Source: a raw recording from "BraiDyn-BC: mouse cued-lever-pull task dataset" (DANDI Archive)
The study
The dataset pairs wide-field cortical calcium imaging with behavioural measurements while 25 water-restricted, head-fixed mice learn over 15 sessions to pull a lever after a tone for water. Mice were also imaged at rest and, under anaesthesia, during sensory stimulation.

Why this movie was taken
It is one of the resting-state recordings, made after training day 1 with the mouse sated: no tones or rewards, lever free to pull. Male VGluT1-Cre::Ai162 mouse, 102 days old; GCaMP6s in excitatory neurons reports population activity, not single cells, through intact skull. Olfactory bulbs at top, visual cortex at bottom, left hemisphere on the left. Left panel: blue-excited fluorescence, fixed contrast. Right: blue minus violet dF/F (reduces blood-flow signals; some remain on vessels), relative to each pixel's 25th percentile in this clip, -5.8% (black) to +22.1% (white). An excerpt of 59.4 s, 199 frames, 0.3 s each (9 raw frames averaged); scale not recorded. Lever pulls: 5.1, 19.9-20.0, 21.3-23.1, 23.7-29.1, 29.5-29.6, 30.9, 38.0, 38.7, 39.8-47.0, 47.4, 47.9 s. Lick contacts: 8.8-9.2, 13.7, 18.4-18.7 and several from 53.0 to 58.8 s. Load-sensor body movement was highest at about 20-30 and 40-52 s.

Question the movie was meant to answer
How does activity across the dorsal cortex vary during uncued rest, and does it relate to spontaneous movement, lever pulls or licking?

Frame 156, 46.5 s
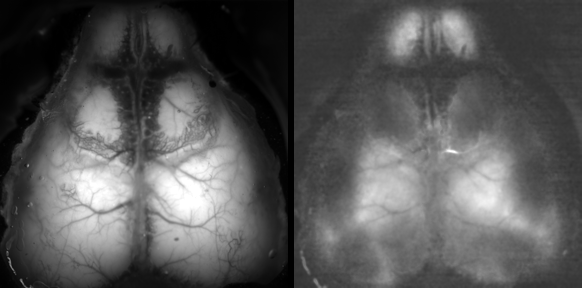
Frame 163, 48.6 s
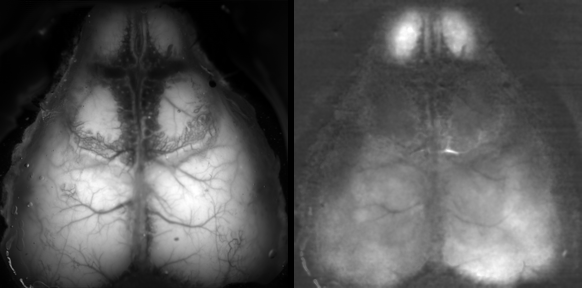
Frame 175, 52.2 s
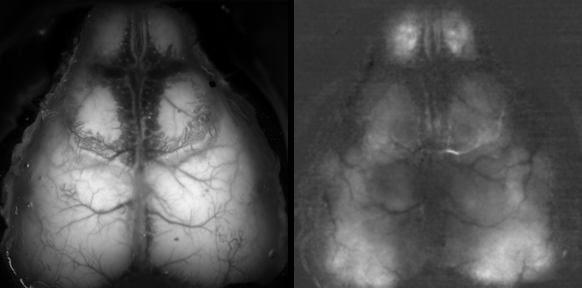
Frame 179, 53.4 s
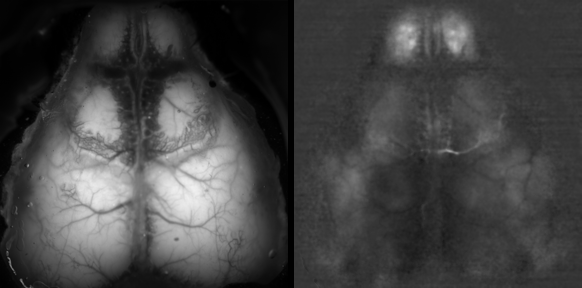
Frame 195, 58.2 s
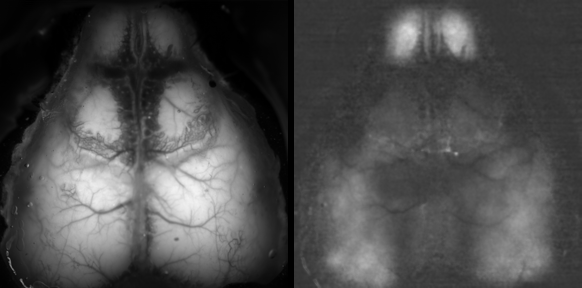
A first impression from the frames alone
One-sided bulb and opposite-sided cortical events fit a face-directed action moving from left to right. Frames: after the long pull, right visual cortex surges at 48.6 s, a right lateral focus stands out at 49.2 s, and the left bulb dims by 49.2 s and stays dim at 50.7 s. The right bulb dims later (notes, 51.6 s) as left lateral somatosensory cortex lifts, and visual dominance is on the left at 54.3-55.8 s. Known: nasal input is ipsilateral, while whisker and much visual input is contralateral. A left-face event should therefore affect the left bulb and right cortex. Inference: a forepaw wipe or grooming bout, left side first, followed by licking, would explain several asymmetries the notes treat separately, including the medial somatosensory drop while movement stays high. This is one bout, and the delays between areas do not match exactly.

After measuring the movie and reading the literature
One smell centre goes quiet while other stays on
Once, in one awake head-fixed mouse, the left olfactory bulb went quiet for about two seconds while the right one stayed active, and then the right one went quiet too; a briefly covered nostril is a likely but unchecked cause.

What could not be tested comes first: no video or airflow record was available, so no paw, wipe or blocked nostril was seen. One event was found, in one of six movies.

The two bulbs normally rise and fall together, with left-right correlation 0.94 in this clip and 0.95-0.99 in the others. Just after the last lever pull, the left bulb falls from 17.7% to 1.1% between 48.6 and 49.8 s while the right rises to 16.3%. The difference is 15 points; elsewhere in all six movies it never exceeds 4.5. The fall covers nearly the whole bulb, is in raw blue fluorescence, and has little implied violet change. Bulb motion is within 0.04 px and no bulb pixel is saturated during the dips. Averaging nine raw frames could blur timing but not create a 2 s one-sided loss. The per-pixel baseline and the excerpt do not act on one side at one moment.

The right bulb then falls to 1.3% at 51.6 s. But at 51.3 s both are low, and the opposite difference of 4.7 points hardly exceeds ordinary variation. The neat left-then-right sequence is thus less secure than the left collapse.

Reduced airflow in the left nostril is the most economical cause. Bulb input is ipsilateral, and occlusion makes the open side carry more air (PMC3368527), which fits the right-bulb rise. Against it, occlusion leaves some activity, and 52 of 55 pull ends lack such an event. A paw is one possible cause.

The cortical half of the reader's story is mostly unsupported. Right visual and posterior-lateral cortex are stronger at 48.3-50.7 s, but the same bias occurs at 22-24 s without a left-bulb dip, part of it precedes the event, and it persists during the right-bulb low. Left visual lead follows over 1 s after right-bulb recovery, partly with licking. Visual signal is clipped on the display in frames 167-173 and inflated by blood flow later. Mirror-matched tests show no consistent bulb-cortex relation.

The source passages read describe bulb activity following pupil dilation, not side differences. The nearest opened work concerns imposed nostril blockage. What remains new is a single spontaneous one-sided bulb collapse, checkable in the archive's videos.

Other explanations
1) Left nasal blockage without a paw (spout, lever or holder contact, mucus, sneeze): same bulb prediction, not excluded, about 0.25. Licks begin at 53.0 s, but the sensor detects only tongue contact.
2) Breathing or sniffing change: a two-sided pause explains the joint low at 51.3 s but not the left-only phase; about 0.3 for the second part only.
3) Central one-sided suppression of the bulb: not excluded by imaging; about 0.15.
4) Haemodynamics, motion, shading, saturation: contradicted for the bulbs; about 0.03.
5) Cortical asymmetry unrelated to the bulb: at 22-24 s the same right bias (visual +4.0, posterior-lateral +5.2, barrel box +3.3) occurs with the left bulb slightly higher. About 0.65.
6) Residual blood-flow in visual cortex: implied violet reaches -7 to -8.6% by 51.3-51.9 s, inflating late brightness; the first right surge is also in raw blue (13.1 right, 7.3 left at 48.6 s).

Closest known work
Nearest: PMC3368527 (opened, passages), review of unilateral naris occlusion: airflow falls on the blocked side and the open side carries more. Same direction; differs in being imposed and lasting. It also states that deprivation is incomplete. What is left as new: one spontaneous left-bulb collapse with right-bulb rise, in seconds, in an awake mouse.
PMC8018761 (opened, passages): one-day nostril plug lowers activity markers in the bulb; no live comparison of both bulbs.
PMC3610170 (opened, passages): awake bulb output fluctuates globally with sniffing; no one-sided loss in the passages read.
PMC8422849 (opened, passages): each bulb carries separate information; optogenetic.
PMC12506969 (opened, passages): mice sense airflow through the bulb; no one-sided transient block in the passages.
PMC13609482 (opened) no match for grooming; PMC10645427 (opened) mentions orofacial movements, no grooming passage.
PMC8007577 (not opened, abstract): respiratory drive of the bulb through mechanosensitivity.

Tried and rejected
Against the reading: (a) no repeat in 5 movies, and 52 of 55 pull ends without it. (b) Bulb and cortex asymmetry: with mirror-matched boxes, shift-test p 0.13-0.93 in all 18 tests; in the main movie, full-length r -0.06 to +0.17; outside the event -0.28 to -0.46, where a shared one-sided LOSS as proposed also predicts negative r, so that sign alone neither supports nor refutes it. My earlier unmatched boxes gave one p below 0.01 of 24 (rec_16130677, r -0.32), which disappeared with matched boxes (p 0.45). My first report called these negative values opposite to the prediction; that was wrong: a left-bulb fall with right cortical gain makes both left-minus-right differences negative, giving POSITIVE r, but grading by a bulb fall versus a bulb rise is not defined by the reader, so I use them only as no consistent relation. (c) The right dip is not securely one-sided. (d) Visual surge at 48.3 s begins about 0.6 s before the left bulb falls; GCaMP6s decay and 0.3 s averaging could delay the visible fall, so this is weak evidence against. (e) Left lateral lift seen with unmatched boxes vanished with matched ones. (f) The low rank (0.005) of the lateral asymmetry is post hoc in one clip. Artefact causes for the bulbs rejected: motion, violet signal, shading, saturation.

